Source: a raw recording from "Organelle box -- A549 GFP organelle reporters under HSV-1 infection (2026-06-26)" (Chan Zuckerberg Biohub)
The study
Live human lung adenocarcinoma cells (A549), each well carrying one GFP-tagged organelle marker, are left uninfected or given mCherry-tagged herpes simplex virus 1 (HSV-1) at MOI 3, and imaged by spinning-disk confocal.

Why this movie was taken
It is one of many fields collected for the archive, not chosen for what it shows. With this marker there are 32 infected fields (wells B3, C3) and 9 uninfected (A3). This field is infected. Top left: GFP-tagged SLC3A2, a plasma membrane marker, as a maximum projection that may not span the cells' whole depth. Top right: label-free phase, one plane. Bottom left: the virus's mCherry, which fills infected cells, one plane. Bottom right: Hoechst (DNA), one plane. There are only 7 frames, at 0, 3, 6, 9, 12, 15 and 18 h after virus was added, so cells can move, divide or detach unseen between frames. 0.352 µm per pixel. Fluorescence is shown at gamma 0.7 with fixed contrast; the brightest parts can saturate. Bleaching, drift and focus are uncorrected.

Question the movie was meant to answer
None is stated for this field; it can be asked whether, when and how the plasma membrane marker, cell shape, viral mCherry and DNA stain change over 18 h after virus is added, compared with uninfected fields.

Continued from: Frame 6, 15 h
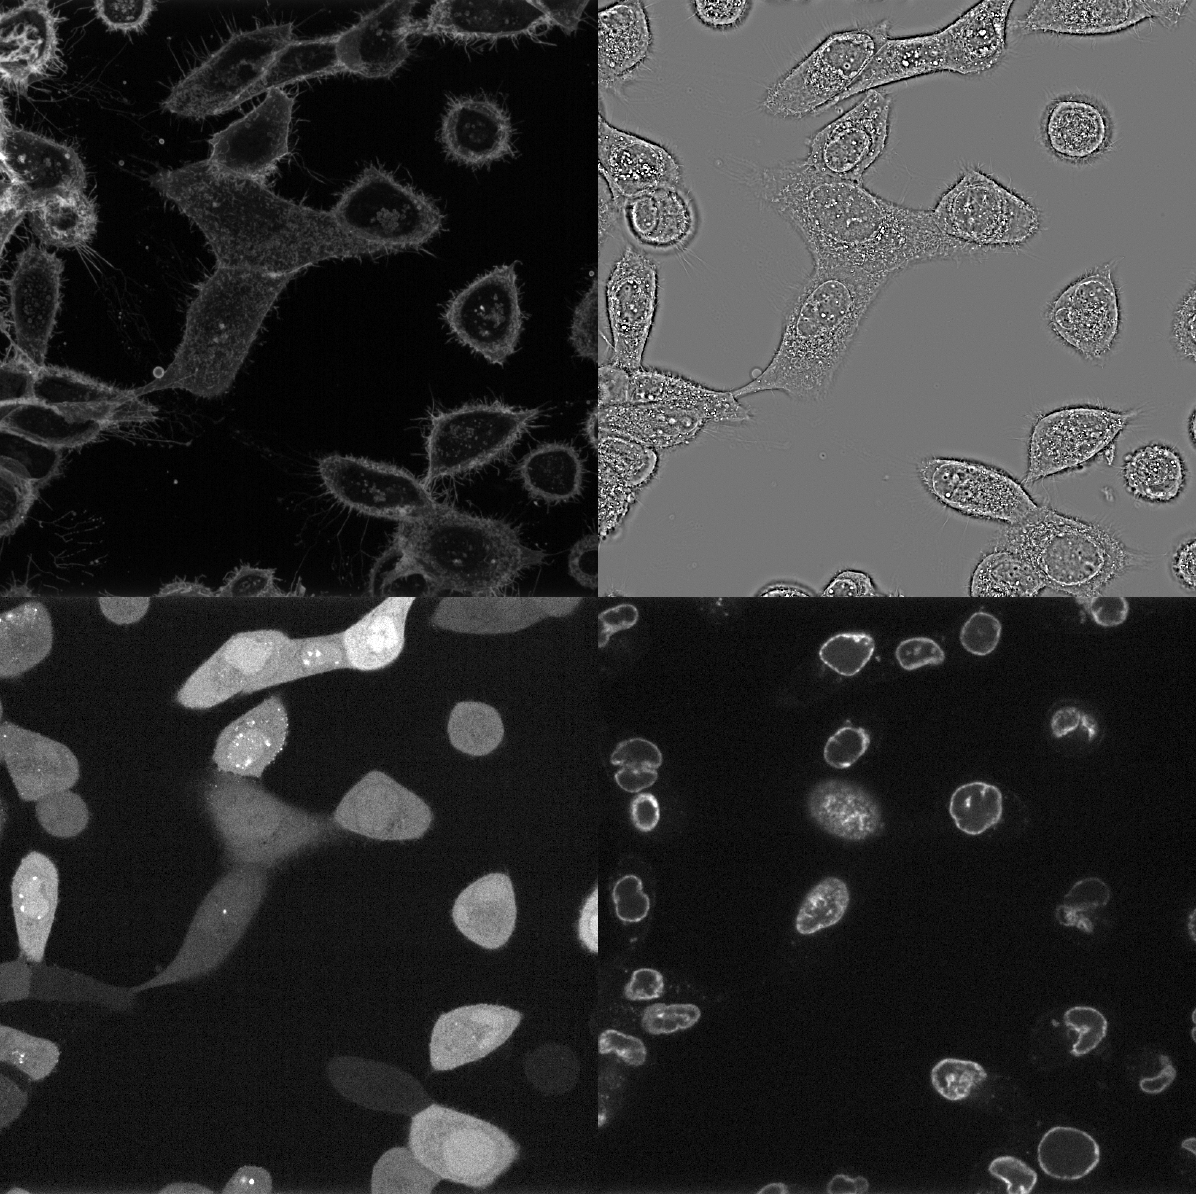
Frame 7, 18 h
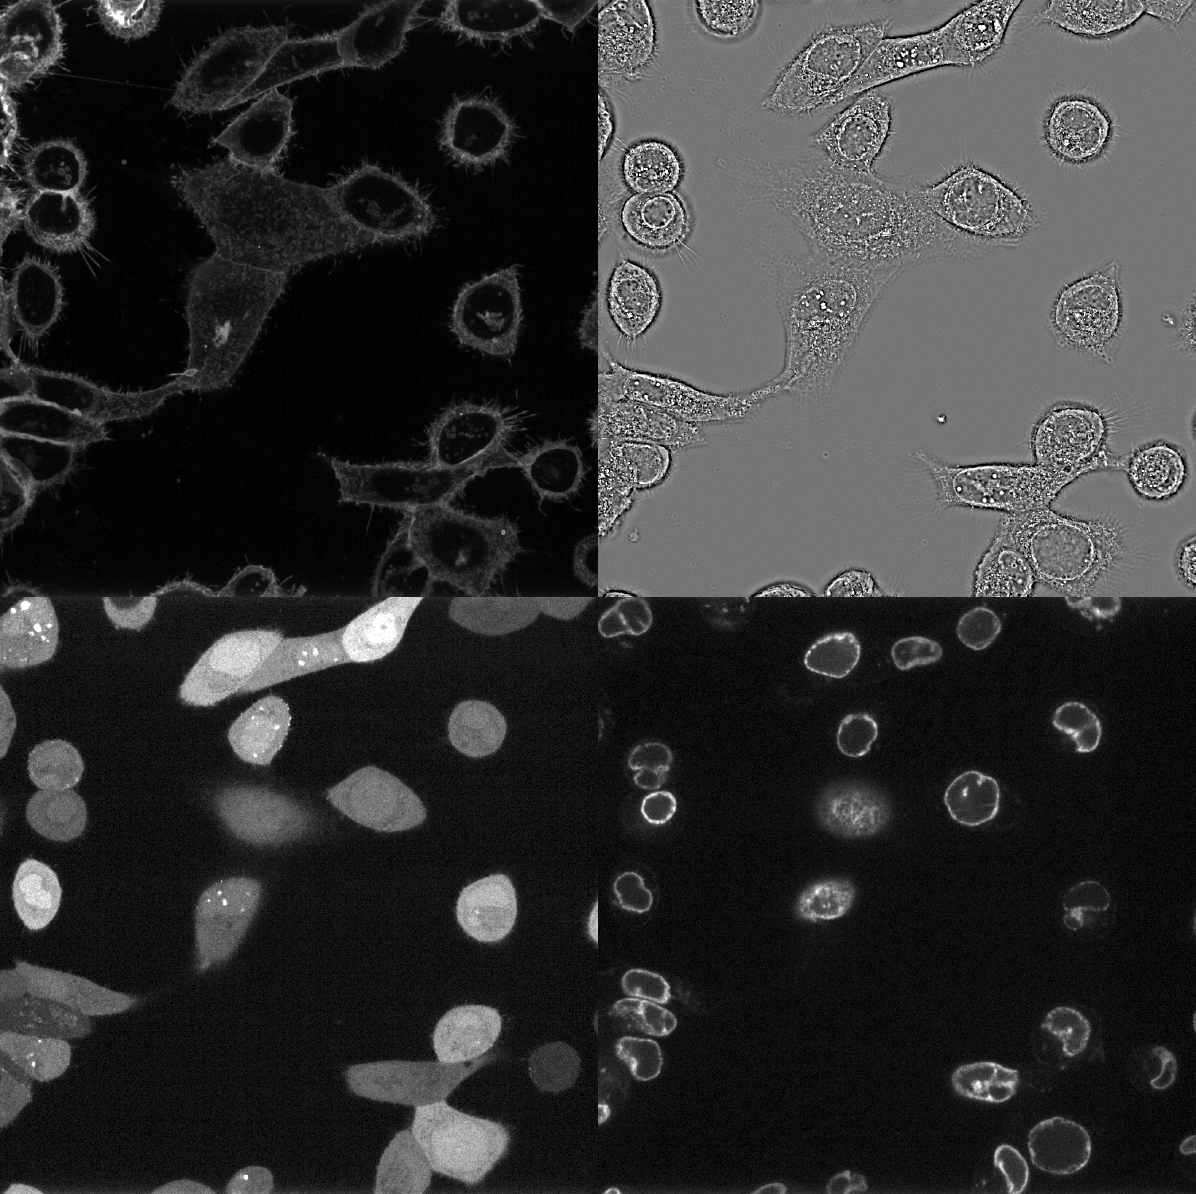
Late-starting cells are catching up in viral gene expression while older infections persist without obvious mass lysis. The last clear holdout, the elongated cell that had pulled away from the flattest cell, is now positive, with mCherry specks and dark areas in its nucleus. The contracted cell with the bent nucleus brightens sharply and stays elongated; its nucleus now holds large dark spaces separated by Hoechst-rich strands, as expected if replication compartments are growing and squeezing host chromatin between them. The flattest cell brightens and gains several mCherry puncta over its nucleus, while the elongated positive cell beyond it also rises. The broad cell still has mottled chromatin, though it is blurred, so its stage is uncertain.

Contraction continues unevenly: one large positive cell rounds up against its neighbour, and the strongly positive spindle cell shortens, its nucleus, already rich in mCherry at 15 h, now more filled.

SLC3A2 still outlines cells, but rims of several cells that have stayed round are now only about half as bright as at 6–9 h, a fall not seen over uninfected fields. The contact between the broad and flattest cells is distinct again, so its fading at 15 h was probably not lasting loosening. A bright SLC3A2 cluster returns beside the flattest cell's nucleus, while clusters diminish in some other infected cells, suggesting transient membrane folding or trafficking rather than a fixed infection stage.

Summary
HSV-1 takes over these A549 cells at different rates, turning their nuclei into viral replication sites while SLC3A2 stays at their surfaces but fades. At 0 h the cells are mostly flat, mCherry-negative and have mottled chromatin. By 3 h one cell expresses viral mCherry and several negative cells have contracted. At 6 h more cells express it, and many nuclei confine Hoechst to a rim, probably because replication compartments displace host chromatin; some of these cells are still mCherry-negative. By 9 h most cells are positive. The broad central cell follows at 12 h, when the flattest cell and the cell with the bent nucleus are only just detectable; the last clear holdout turns positive at 18 h. From 12 h, mCherry concentrates in some nuclei. The nucleus beside the broad cell becomes an emptied, rounded shell, whereas the broad cell retains mottled chromatin. Contraction is uneven and partly reversible, no mitosis is caught, and no mass lysis is visible. Late expression could reflect secondary spread or delayed primary infection.

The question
Largely yes, with comparison fields. Viral mCherry rises from none at 0 h to one cell at 3 h, most by 9 h and nearly all by 18 h; two other infected fields show none at 3 h and several cells at 6 h. Rimmed nuclei go from 1 of 21 measured at 3 h to 8 of 19 at 6 h and 13 of 16 at 18 h, but are almost absent in two uninfected fields. Those uninfected cells stay flat, divide and close the gaps, with only dividing cells obviously rounded at 3 h, so contraction and loss of spreading go with the infected wells; uninfected fields from one well cannot exclude inoculum or well effects. SLC3A2 stays at surfaces and retraction fibres, but signal over cell area falls about 45% from 3 to 18 h here and similarly in two other infected fields, and rims of tracked round cells roughly halve. Uninfected fields do not show this decline, which argues against bleaching. The projection and changed shape still prevent a firm measure of protein loss. Host shutoff [PMC7925104] or viral remodelling of the surface [PMC7539533] could cause it.

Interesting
First, many cells contract before mCherry appears, while the flattest cells express late. Early infection may weaken adhesion, or spread cells may be slower to infect. The order is clear and the uninfected fields lack it, but the cause is uncertain. In HeLa cells, HSV-1 shape change was reported only from 8–10 h [PMC6249643]. Frequent imaging with UV-inactivated virus and an immediate-early reporter would test this.

Second, nuclear mCherry is not a simple clock. The first positive cell has two puncta over its nucleus at 6 h and about four by 9 h, with no clear gain later, whereas both its neighbours, positive later, concentrate mCherry throughout theirs from 12 h. This could reflect nuclear-envelope changes, altered reporter retention or aggregation. I am fairly sure of the difference, not its cause; ICP8 and lamin staining plus photobleaching recovery would help.

Third, branched SLC3A2 clusters appear in the flattest cell while mCherry-negative at 9 h, vanish at 12 h, and a cluster returns at 18 h. They may be membrane folds or endocytic trafficking. Confidence is moderate; z-stacks, surface-antibody uptake and endosome markers in both conditions would distinguish these and show whether they account for the fading surface.

